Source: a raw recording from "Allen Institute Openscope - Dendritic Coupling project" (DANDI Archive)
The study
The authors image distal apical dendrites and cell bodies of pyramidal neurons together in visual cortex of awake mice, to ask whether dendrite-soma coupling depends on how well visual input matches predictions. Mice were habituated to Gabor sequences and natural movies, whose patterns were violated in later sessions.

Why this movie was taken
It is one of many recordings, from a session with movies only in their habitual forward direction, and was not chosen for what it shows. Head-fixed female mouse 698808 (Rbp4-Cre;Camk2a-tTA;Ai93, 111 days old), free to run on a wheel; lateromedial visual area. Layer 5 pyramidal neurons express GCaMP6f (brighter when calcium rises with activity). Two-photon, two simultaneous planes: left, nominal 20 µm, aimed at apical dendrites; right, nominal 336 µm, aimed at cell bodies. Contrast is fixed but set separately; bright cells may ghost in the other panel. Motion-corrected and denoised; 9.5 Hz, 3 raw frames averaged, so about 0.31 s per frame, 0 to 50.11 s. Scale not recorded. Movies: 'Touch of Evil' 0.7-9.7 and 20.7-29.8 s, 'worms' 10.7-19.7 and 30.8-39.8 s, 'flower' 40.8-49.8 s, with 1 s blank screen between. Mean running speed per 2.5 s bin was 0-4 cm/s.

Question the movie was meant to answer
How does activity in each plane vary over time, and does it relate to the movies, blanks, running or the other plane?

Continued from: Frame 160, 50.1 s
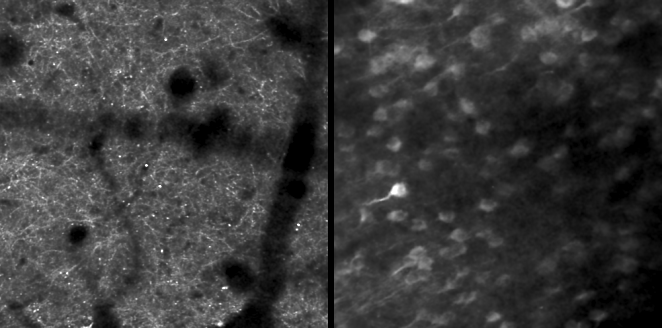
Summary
Layer 5 pyramidal neurons combine input near their cell bodies with input to apical tufts, and spikes or calcium events can link these compartments. GCaMP6f showed activity in both planes as sparse and brief. Somata took turns through movies and blanks, while most stayed near baseline. Strong bursts probably loaded much calcium, as somata often took one to two seconds to recover. Thin processes usually dimmed sooner, in line with faster kinetics in dendrites than somata in primary visual cortex (PMC6974354).

Tufts were mostly a steady mesh, punctuated by branch-level episodes at 2.5-2.8, 12.9, 15.8, 21.7-23.6, 29.6, 31.2-32.5, 35.9-36.9 and 38.4 s. Whole stretches of dendrite lit, then usually faded within about a second, fitting regenerative calcium entry or backpropagating spikes. Large tuft episodes came with somatic activity, but many bursts had no obvious tuft counterpart, as at 17.6 s. During "flower" (40.8-49.8 s), both planes were less active and tuft events were small and local.

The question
The movie answers it partly. The planes rise and fall together more than the single bursts suggest: the area active in each correlates at about 0.73 without lag, against at most 0.28 when one plane is shifted by 3 s or more, and this is not explained by ghosting or image shifts. The link is asymmetric, since somata often fire above a steady mesh. In primary visual cortex about 40% of somatic events fade before the tuft, whereas few tuft events lack a somatic one (PMC6974354).

Activity also follows running. In 2.5 s bins with wheel movement, active tuft area is about three times and somatic area twice that of still bins (rank correlation about 0.74 in both), and it peaks in the fastest bin, 30-32.5 s. A second recording of this mouse agrees and a third only weakly. Walking is not required, as the 35.9 s event came with the wheel still. Cause is not shown; arousal or movement signals could raise activity.

Movie content shows less. Somata fire in blanks (10.4, 30.6 s). One upper-cluster soma burst 2.8-3.1 s into both "Touch of Evil" presentations, and an upper-edge cell near 2 s. The tuft episodes at matching times used mostly different branches, and the shared 5.1 s latency in "worms" involved different branches. "Flower" plays once. Within-neuron coupling remains unresolved.

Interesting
1. A winding tuft branch near the lower edge lit around the end of the first three movies (9.8, 19.9, 29.6-29.9 s), and at no other time, but not at the last two. It may receive an offset or feedback signal that adapts, or vanishes when the mouse is still. It was noticed among about 90 segments, so my confidence is moderate. Many offsets, with running and pupil records, would test it.

2. The forked left-edge branch and the dark-zone soma brightened together at 15.8 and 21.7 s, the branch's only two clear events. They could be one neuron or share input. My confidence in a shared neuron is low to moderate. Sparse labelling and tracing through depth would test it.

3. What is probably one mid-field soma burst at 31.5, 35.6, 38.4 and 40.7 s, spanning "worms" and the blank, but the tuft branches that rose with it at 38.4 s stayed dark the other times. Either its bursts invade the tuft variably or those branches belong to other neurons. My confidence in a link is low. Faster imaging of traced single tufts would separate these.

